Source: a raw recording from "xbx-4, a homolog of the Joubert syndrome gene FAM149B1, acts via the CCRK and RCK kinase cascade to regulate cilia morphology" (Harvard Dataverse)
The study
The authors film GFP-tagged XBX-4, the worm homolog of the Joubert syndrome protein FAM149B1, in sensory cilia of live C. elegans, either wild type or mutant for dyf-18 (the CCRK kinase). The deposit covers amphid and AWA cilia in the head and phasmid cilia in the tail, with kymographs and particle velocities.

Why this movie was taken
It is one of several wild-type phasmid recordings. All deposited recordings are included, whether used for kymographs, filed as not moving or discarded; which group this one belongs to is not stated, so movement should not be assumed. Grey is XBX-4::GFP, expressed from the xbx-4 promoter (promoter and tag order inferred from the file name). Dendrites and autofluorescence may also be visible; nothing is labelled in the frames. Single plane, one channel (488 nm), 279 frames 0.301 s apart, 0 to 83.6 s; 512 x 512 px at 0.133 µm per pixel (field about 68 µm). No stimulus is recorded; age, immobilisation and orientation are unknown. Lightly smoothed, fixed contrast, gamma 0.5, bright spots may clip, no bleach correction. Probably motion-aligned, so shifting black edges and whole-image jumps or rotations can be artefacts.

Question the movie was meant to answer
Where is XBX-4::GFP in wild-type phasmid cilia, and does any of it move along them, and if so how fast?

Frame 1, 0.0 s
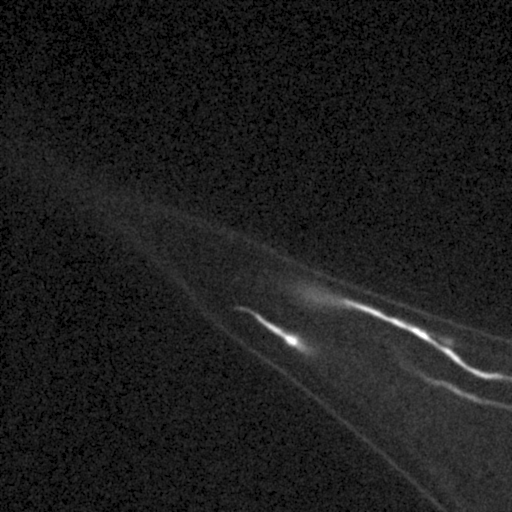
The phasmids are paired chemosensory organs in the worm's tail, each housing two neurons, PHA and PHB. Their dendrites run backward from cell bodies in the lumbar ganglia and end in cilia that reach a pore in the cuticle. Cilia make no protein, so their contents must enter at the base by diffusion or intraflagellar transport (IFT). In other *C. elegans* work, kinesin-2 motors carry trains tipward at roughly 0.7 to 1.3 µm/s and dynein returns them. This recording asks whether XBX-4, homolog of a Joubert syndrome protein, rides such trains or stays put.

At the start, XBX-4::GFP fills a process about 9 µm long, the right size for a phasmid cilium, or two overlapping. The protein is most concentrated at its headward end, probably the ciliary base, with a blur of distal dendrite leaving the focal plane behind it. Just tailward of this pool the signal dips to about half, perhaps at the transition zone, then recovers along roughly 4 µm of shaft and drops to about a tenth of the pool in the outer 3 to 4 µm. Such a step fits the doublet and singlet regions of phasmid axonemes [PMC4263411], although no marker confirms it here.

Two longer processes farther forward are probably dendrites, so the reporter is not exclusively ciliary. The fainter fades out in a curve away from this cilium's base, so it probably does not serve it; the brighter could belong to the opposite phasmid or the tail neuron PQR. Its uneven brightness may be local accumulation or focus, and one frame cannot reveal transport.

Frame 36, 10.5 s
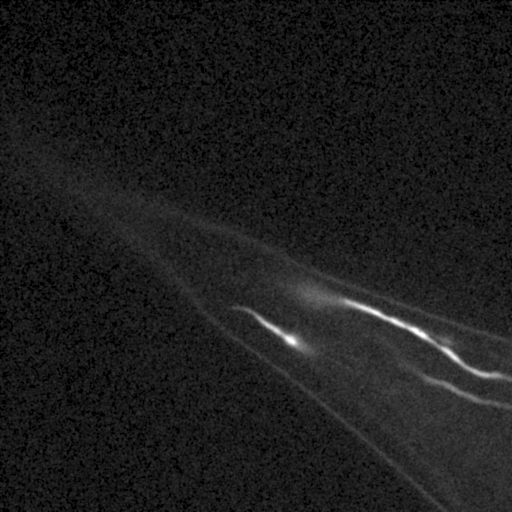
XBX-4::GFP keeps the same distribution over these 10 s: its strongest pool stays at the presumed ciliary base, and signal thins toward the tip without visibly filling or emptying the cilium. Such a pattern fits either protein anchored at the base or a steady state in which import balances exit, because molecules can turn over while the total stays constant.

At typical IFT speeds a train would cross this cilium in roughly 7 to 13 s, so several could have passed. No distinct particle can be followed here, but small trains could be hidden by the bright resident pool or missed between the sampled moments, so transport remains open.

In the brighter anterior process, the swelling-like bright stretches also hold their places, making them more likely stable accumulations or bends through the focal plane than travelling cargo. Slight fading of the small spot beside it, and of the fainter process's tailward end, is probably a focus shift or bleaching.

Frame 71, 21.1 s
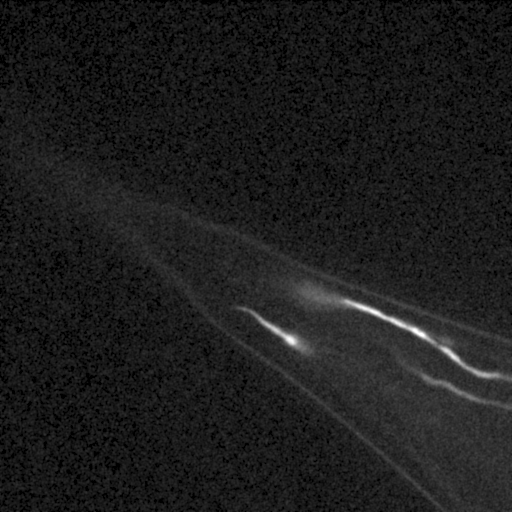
XBX-4::GFP now shows a first sign of transport: a faint train moves tipward along the cilium. It is traceable from about 13.8 s just beyond the presumed base and crosses some 4 µm of shaft by about 17 s, at roughly 1.1 to 1.35 µm/s, followed by a dimmer gap moving in parallel. It probably runs on toward the tip, where the trace becomes uncertain. The speed fits kinesin-2-driven IFT, so at least some XBX-4 probably rides trains. It carries only about 10% more signal than the protein around it, which is why it cannot be picked out by eye in single frames. The large pool at the base and the labelled shaft otherwise keep their arrangement, so most XBX-4 is retained or turning over in balance.

The tissue forward of the cilium twitches at 11.1, 16.6 and 18.7 s. Both dendrite-like processes and the body outline move sideways by about 0.2 µm and return within about half a second, probably weak muscle contractions. The tailward end of the fainter dendrite is again traceable as a thin curved strand, which favours a small shift through the focal plane as the cause of its earlier fading. The swellings in the brighter process hold their places, behaving as fixed features rather than travelling cargo.

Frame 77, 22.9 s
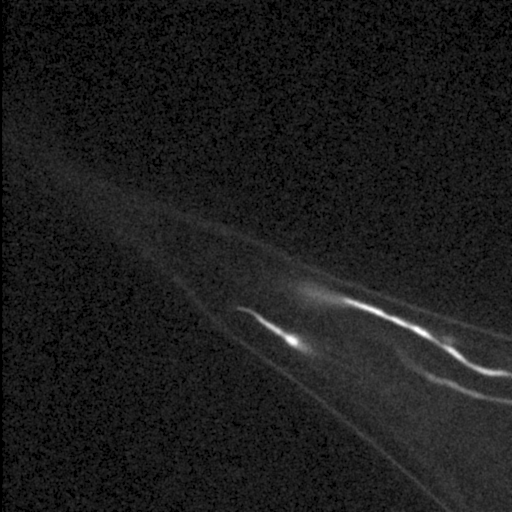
The tail twitches, while XBX-4::GFP in the cilium stays as it was. Between 22.6 and 22.9 s both dendrite-like processes jump sideways together by about 0.4 µm, toward the body wall beside the brighter one. The body outline forward of the cilium moves the same way by about half as much, while the cilium and the tail spike hardly move. The fainter dendrite also runs slightly more smoothly. The displacement grows with distance from the cilium and does not swing the tail the other way, so it is not a rotation of the image but a real deformation of the tissue. It is larger than the twitches at 11.1, 16.6 and 18.7 s and probably has the same cause, a weak muscle contraction. Dendrites are flexible and would be expected to yield passively, so this is not evidence of growth.

At typical IFT speeds a train would move about 1.3 to 2.3 µm in these 1.8 s, yet no distinct spot can be followed out of the basal pool. The brighter process's swellings also keep their spacing, which supports fixed features there. Dim trains within the labelled cilium remain possible.

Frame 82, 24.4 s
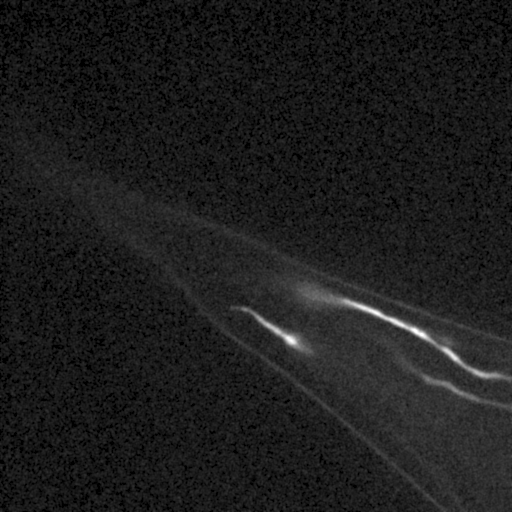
The twitch is over, and the tail has sprung back to its earlier position while XBX-4::GFP stays distributed as before. Both dendrite-like processes are still displaced by about 0.35 µm at 23.2 s and are almost back where they started by 23.5 to 24.1 s, together with the nearby body outline and with a cilium that barely moves. A push lasting only about half a second, followed by full recovery, fits a weak muscle contraction and elastic recoil of soft tissue better than slippage in the mount. The fainter dendrite's slight smoothing reverses at the same time.

The fine distal end of the cilium brightens and can be traced about 0.4 µm farther than before. That is far too fast for axoneme growth, so the tip has probably tilted back into focus, which also fits its earlier dimming.

A train at typical IFT speed would cover about 1 to 2 µm in this time, yet no spot can be followed leaving the basal pool. The sharp dot beside the brighter process at 23.8 s lasts a single frame and lies off the process, so it is probably a detector event rather than a particle.

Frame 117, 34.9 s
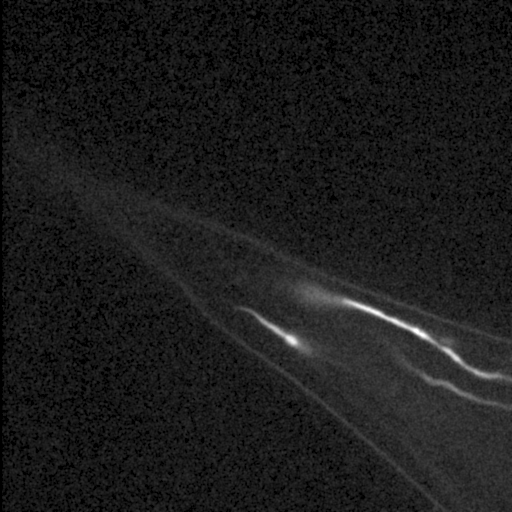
XBX-4::GFP is again carried tipward in the cilium. A second faint train can be followed from about 24.7 s, starting just beyond the presumed base, to about 29.6 s some 4 µm farther along the shaft, at roughly 0.75 to 0.95 µm/s. It is slower than the train that left at 13.8 s, but both fall in the range of kinesin-2 transport; in phasmid cilia, trains are driven by two kinesin-2 motors and speed up as the faster one takes over [PMC11043347]. It stands only about 7% above its surroundings, so the resident pool still dominates: the base stays bright and fixed, and signal still thins toward the tip. No returning train can be followed, which may mean only that returning protein is too dim to see.

The finest distal stretch of the cilium fades again. Such a reversal supports tilt through focus rather than a change in axoneme length.

The tissue forward of the cilium twitches weakly once more at 32.5 s and recovers at once. The small spot beside the brighter process stays put, like the neighbouring swellings, and does not behave as cargo.

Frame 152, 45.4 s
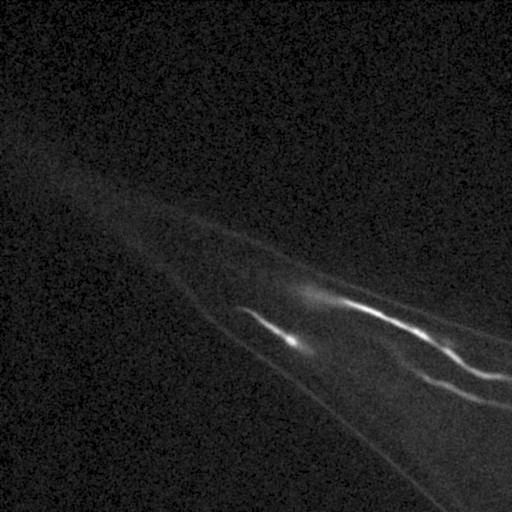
XBX-4::GFP keeps its steady arrangement in the cilium through 45 s, with the basal pool fixed and signal still tapering toward the tip. At typical IFT speeds a train could cross most or all of the cilium in this interval, yet unlike at 13.8 and 24.7 s no train can be followed clearly along it. Trains bright enough to see are therefore infrequent, while dimmer ones may still be passing. A persistent base-heavy pattern suggests that the base retains XBX-4, or that its entry and exit are balanced.

The tail keeps twitching. At 36.1 s, and more weakly at 39.7 and 42.7 s, both dendrite-like processes and the body outline forward of the cilium move sideways by about 0.15 to 0.3 µm and return within about half a second. These brief, repeated pushes fit weak muscle contractions, with the dendrites bending passively. The fainter dendrite's kink softens a little in the same period. The spot beside the brighter process blurs into it without travelling, probably a focus change, and the neighbouring swellings hold their places.

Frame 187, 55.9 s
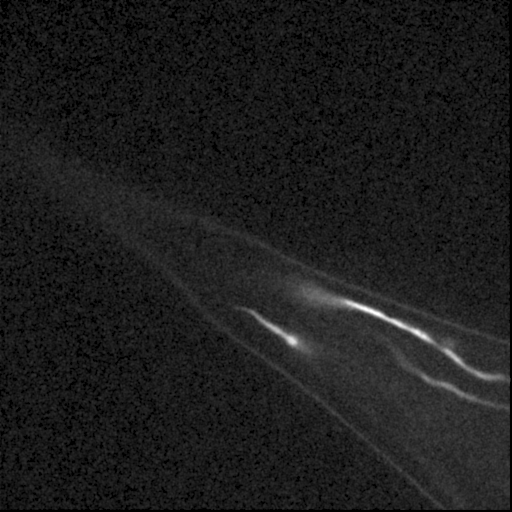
XBX-4::GFP keeps its base-heavy distribution in the cilium through 55.9 s, but the whole cilium is growing dimmer. Compared with the start, the presumed base, the shaft and the blurred distal dendrite behind it have lost roughly a third or more of their signal. They fade together and slowly, so the cilium is probably sinking out of the focal plane, with some bleaching, rather than exporting protein. The anterior half of the brighter process also fades while its tailward end brightens, as expected if the tail is slowly tilting.

A train at typical IFT speeds could have crossed the cilium about four to eight times since the start. Only two have stood out, at 13.8 and 24.7 s, and none can be followed clearly in this interval. Trains as bright as those are therefore infrequent, and dimmer ones remain possible.

The tissue forward of the cilium twitches briefly at 45.8 s and more weakly at 50.3 s. The spot beside the brighter process separates from it again without travelling, and neither dendrite shows remodelling.

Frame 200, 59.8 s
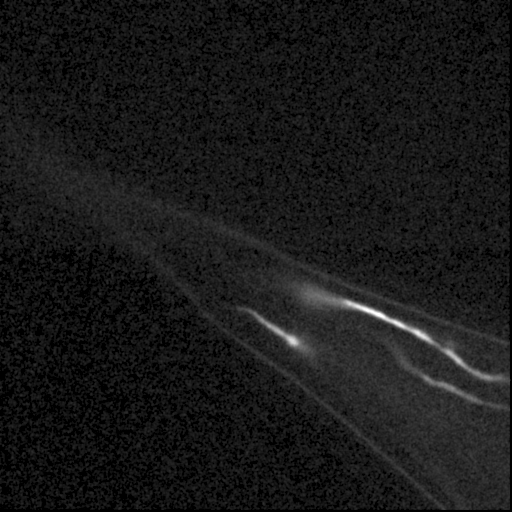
XBX-4::GFP stays in its base-heavy arrangement, with no visible loading or emptying of the cilium over these 4 s. At typical IFT speeds a train would travel about 3 to 5 µm, a third to over half of the cilium, and only about 0.4 to 1.2 µm between the moments compared here. Even at this closer spacing no spot can be followed out of the basal pool or back from the tip. That modestly strengthens the case against large, bright trains, but dim ones could still be lost in the labelled shaft. The darker surroundings at 59.8 s extend outside the worm, so they reflect the detector rather than protein loss.

The spot beside the brighter process merges with its edge again without travelling along it. It is probably a small swelling or side bulge of that neurite, seen at changing focus as the tail tilts slightly. The fainter dendrite keeps its kink and curved tailward end, with no sign of remodelling.

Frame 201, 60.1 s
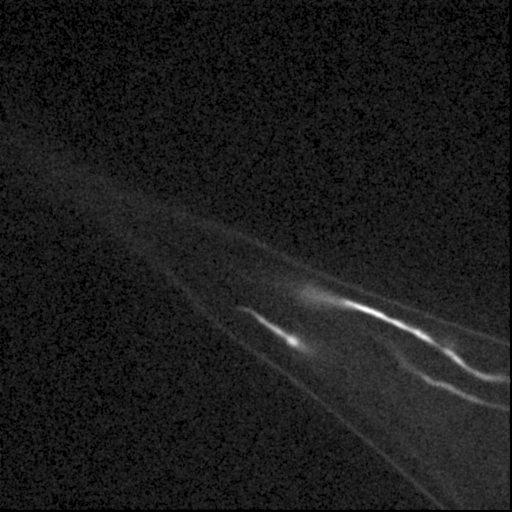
XBX-4::GFP does not visibly redistribute over this 0.3 s. The pool at the presumed ciliary base, the taper toward the tip and the paths of both dendrite-like processes all hold. At typical IFT speeds a train would move only about 0.2 to 0.4 µm, close to the resolution limit, so this step alone cannot show or exclude transport.

The surroundings, including areas outside the worm, brighten again after their dip at 59.8 s. That quick reversal supports a brief detector or background offset rather than any change in protein.

The small side bulge on the brighter process looks a little fainter and more diffuse, and the fainter dendrite's tailward end is slightly weaker. Both changes are within the focus flicker seen earlier, and neither feature travels, so there is no sign of cargo movement or dendrite remodelling.

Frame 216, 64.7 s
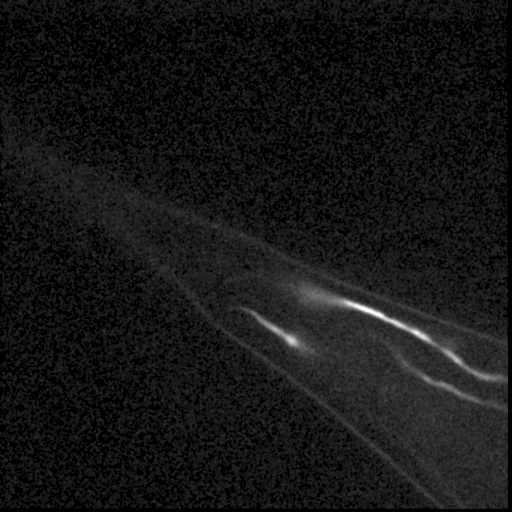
XBX-4::GFP keeps its base-heavy distribution in the cilium for another 4.6 s, with the same basal pool and the same taper toward the tip. At typical IFT speeds a train would cover about 3 to 6 µm in this time, yet no spot can be followed in either direction. This again fits a large retained or balanced pool, with dim traffic possibly hidden in it.

The tail is probably still tilting slightly. Its outline and spike shift a little relative to the cilium, though alignment may contribute, and the side bulge on the brighter process sharpens and blurs without travelling. By 64.7 s a very faint arc can just be made out tailward of that process's blurred end. If real, it may be an out-of-focus continuation of the same neurite, perhaps toward its own cilium, but it is too close to background to identify. The darker surroundings again extend outside the worm, so they do not report protein loss.

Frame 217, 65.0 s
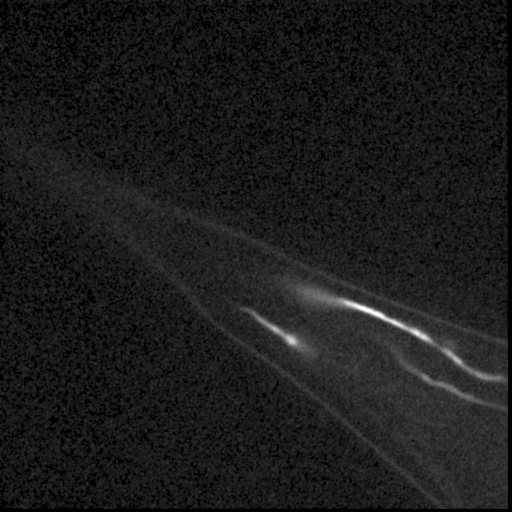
XBX-4::GFP does not visibly redistribute over this 0.3 s. The presumed ciliary base keeps its pool and the shaft its taper, while a train at typical IFT speeds would move only 0.2 to 0.4 µm, so this step says almost nothing about transport.

The two dendrite-like processes also hold their positions, and the fainter one keeps its kink. The brighter process shows a slightly more distinct thin stretch between two swellings beside its side bulge, and the faintest extension at the ciliary tip is harder to see. Both lie within the frame-to-frame flicker and are not signs of cargo movement, remodelling or axoneme shortening.

The very faint arc I noted tailward of the brighter process can no longer be made out. Focus or the raised background could hide it, but it should not be counted as a second cilium.

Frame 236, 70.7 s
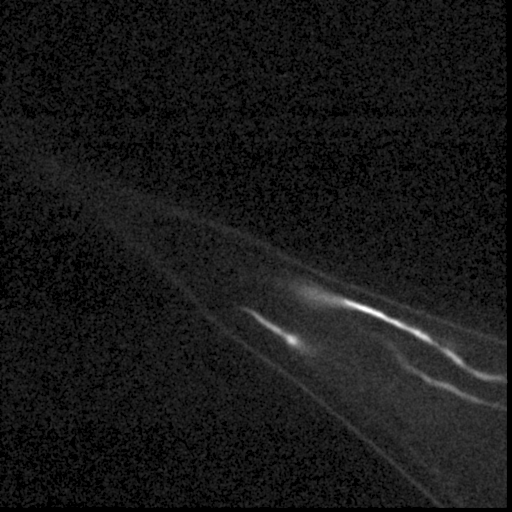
XBX-4::GFP keeps its base-heavy distribution for another 5.7 s, but the cilium goes on dimming: the presumed base and the shaft are now at a little under 60% of their starting signal. Both fade in step and the taper keeps its shape, so this is probably the slow sinking of the cilium through focus, with some bleaching, rather than protein leaving. A train at typical IFT speeds would cover about 4 to 7 µm in this time, half to nearly all of the cilium, yet none can be followed clearly along the shaft. The dimming also makes any train harder to see.

The side bulge on the brighter process grows less distinct without travelling, and the anterior part of that process continues to fade. The fainter dendrite's tailward curve stays traceable; its kink looks softer in the last frame only. Neither neurite shows growth or retraction. The darker background at 70.7 s extends outside the worm, so it does not report protein loss.

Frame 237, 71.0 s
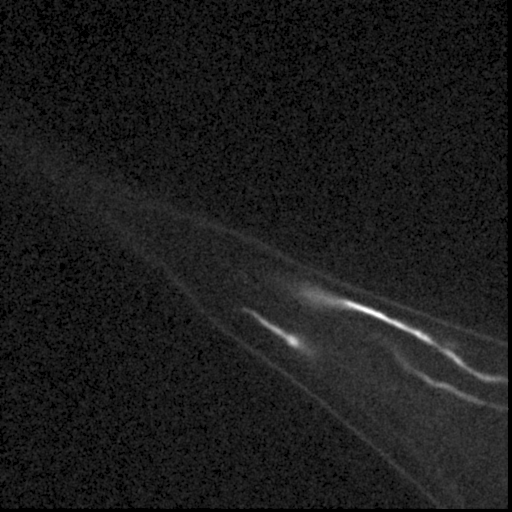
XBX-4::GFP does not visibly redistribute in the cilium over this 0.3 s, and the tail shows no clear movement. The pool at the presumed ciliary base and the taper toward the tip persist, although both remain dimmer than at the start. The dendrite-like processes stay within about 0.1 µm of their previous positions relative to the cilium, unlike during the earlier twitches. The fainter dendrite's kink looks crisper than at 70.7 s, a return to its usual shape after one softer frame, so noise or focus explains it as well as bending does. The brighter process's side bulge shows as a diffuse patch in the same place, and the neighbouring swellings keep their spacing, which again argues against travelling cargo or remodelling.

A train at typical IFT speeds would move only 0.2 to 0.4 µm here, so this step neither supports nor excludes transport.

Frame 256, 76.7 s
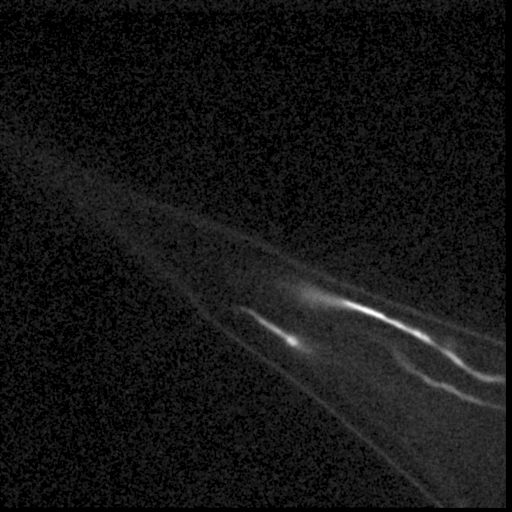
XBX-4::GFP holds its base-heavy distribution for another 5.7 s while the cilium reaches its dimmest so far, with the presumed base and the shaft both near 55% of their starting signal. The out-of-focus tailward end of the brighter process has meanwhile become slightly brighter, and that process's anterior part fainter. Opposite changes in different parts of the field point to the tail tilting through focus, with some bleaching, rather than to the cilium losing XBX-4.

A train at typical IFT speeds would cover about 4 to 7 µm in this time, yet none can be followed clearly along the shaft. Since the start, such a train could have crossed the cilium roughly 6 to 11 times, and only two have stood out. The steady pattern cannot separate anchored protein from balanced exchange; bleaching the cilium and watching for recovery would.

The side bulge on the brighter process sharpens and blurs in place, and the fainter dendrite keeps its kink, so neither suggests travelling cargo or remodelling. The darker background at 76.7 s extends outside the worm.

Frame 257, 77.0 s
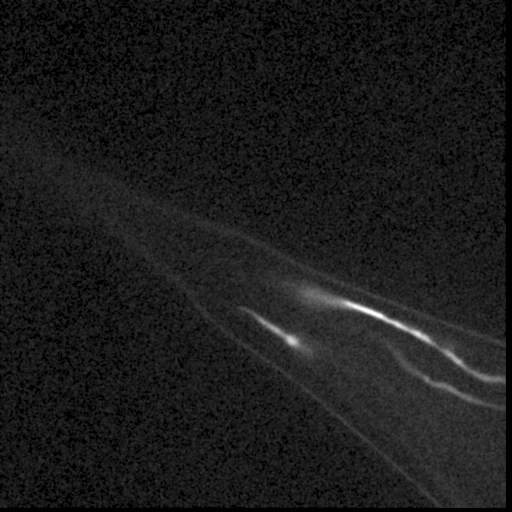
XBX-4::GFP does not visibly redistribute in the cilium over this 0.3 s. The pool at the presumed ciliary base and the taper toward the tip both hold, at the dimmed level reached in the last seconds. A train at typical IFT speeds would move only 0.2 to 0.4 µm, so this step says almost nothing about transport.

The fainter dendrite keeps its kink, which carries a small bright point. It lies at the bend, where more of the neurite may be in focus, and cannot be called cargo from one frame. The brighter process's side bulge sits close to its edge in the same place. Neither dendrite-like process shifts measurably relative to the cilium, so the tail is still at this moment; the brighter background, also present outside the worm, reports nothing about the protein.

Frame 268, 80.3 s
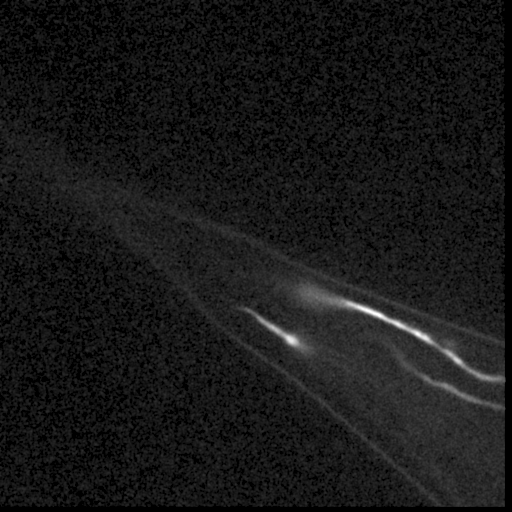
The cilium brightens abruptly. Between about 78 and 80 s XBX-4::GFP signal at the presumed base rises by roughly a third and along the shaft by roughly a quarter, undoing a good part of the slow dimming before it. The distal dendrite behind the base and the fainter dendrite brighten at the same time, while the blurred tailward end of the brighter process dims slightly. Protein could not refill base, shaft and a separate dendrite together within about 2 s, so the tail has probably tilted back and brought this side into focus. That in turn shows that much of the earlier dimming came from focus rather than from XBX-4 leaving or bleaching.

The arrangement within the cilium does not change: the base-heavy pool and the taper toward the tip persist. A train at typical IFT speeds would cover about 2 to 4 µm in this time, but none can be followed, and the refocusing would make one hard to see.

The bright point at the fainter dendrite's kink fades without moving along the neurite, which supports a brief focus effect rather than cargo. The brighter process's side bulge again stands out in the same place. The darker surroundings at 80.3 s extend outside the worm, so they do not report protein loss.

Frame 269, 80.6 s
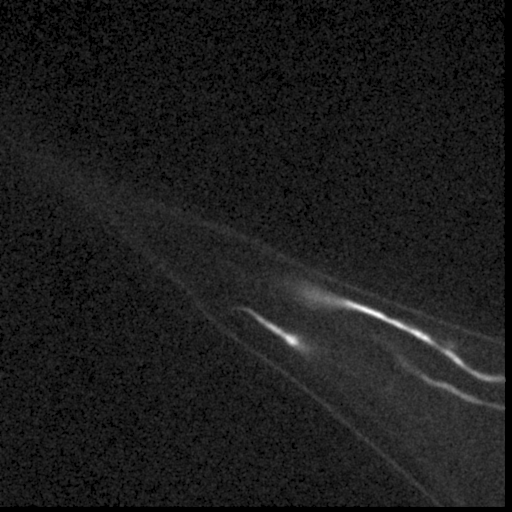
XBX-4::GFP does not visibly redistribute in the cilium over this 0.3 s, and the cilium keeps the brightness it regained after 78 s. The pool at the presumed ciliary base and the taper toward the tip both hold. A train at typical IFT speeds would move only 0.2 to 0.4 µm, so this step cannot settle whether any protein is moving.

The tail is still: neither dendrite-like process shifts relative to the cilium, the fainter one keeps its kink, and the brighter one's side bulge stays in place. The fine ciliary tip shows as a faint hook, and the fainter dendrite's tailward end is a little harder to see, but both changes are within the flicker between neighbouring frames. They are no evidence of axoneme growth or retraction. The brighter background extends outside the worm and does not concern the protein.

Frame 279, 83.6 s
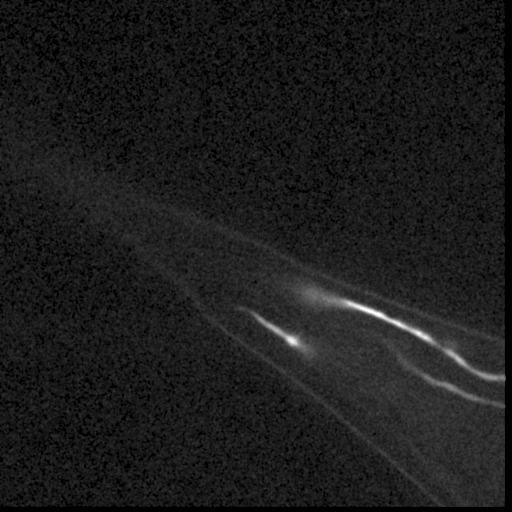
XBX-4::GFP ends the recording arranged as it began, concentrated at the presumed ciliary base and thinning along the shaft toward the tip. The cilium is dimmer, though, at about 65 to 70% of its starting signal. The part regained after 78 s shows that focus explains much of the loss; bleaching, remaining defocus or some loss of protein could explain the rest. A train at typical IFT speeds would cover about 2 to 4 µm in these last 3 s, yet none can be followed clearly in either direction.

The fine tip hook becomes less distinct, while the fainter dendrite's tailward curve is easier to trace. These small changes fit tilt through focus rather than axoneme shortening or remodelling.

Over 83.6 s, a train could have crossed this cilium roughly 6 to 12 times. The stable pattern suggests a largely retained or balanced pool, with a small moving fraction: two faint tipward trains, from 13.8 s at about 1.2 µm/s and from 24.7 s at about 0.85 µm/s, both within the range of IFT. Two trains are too few for a reliable mean speed or rate, and none could be followed back toward the base.

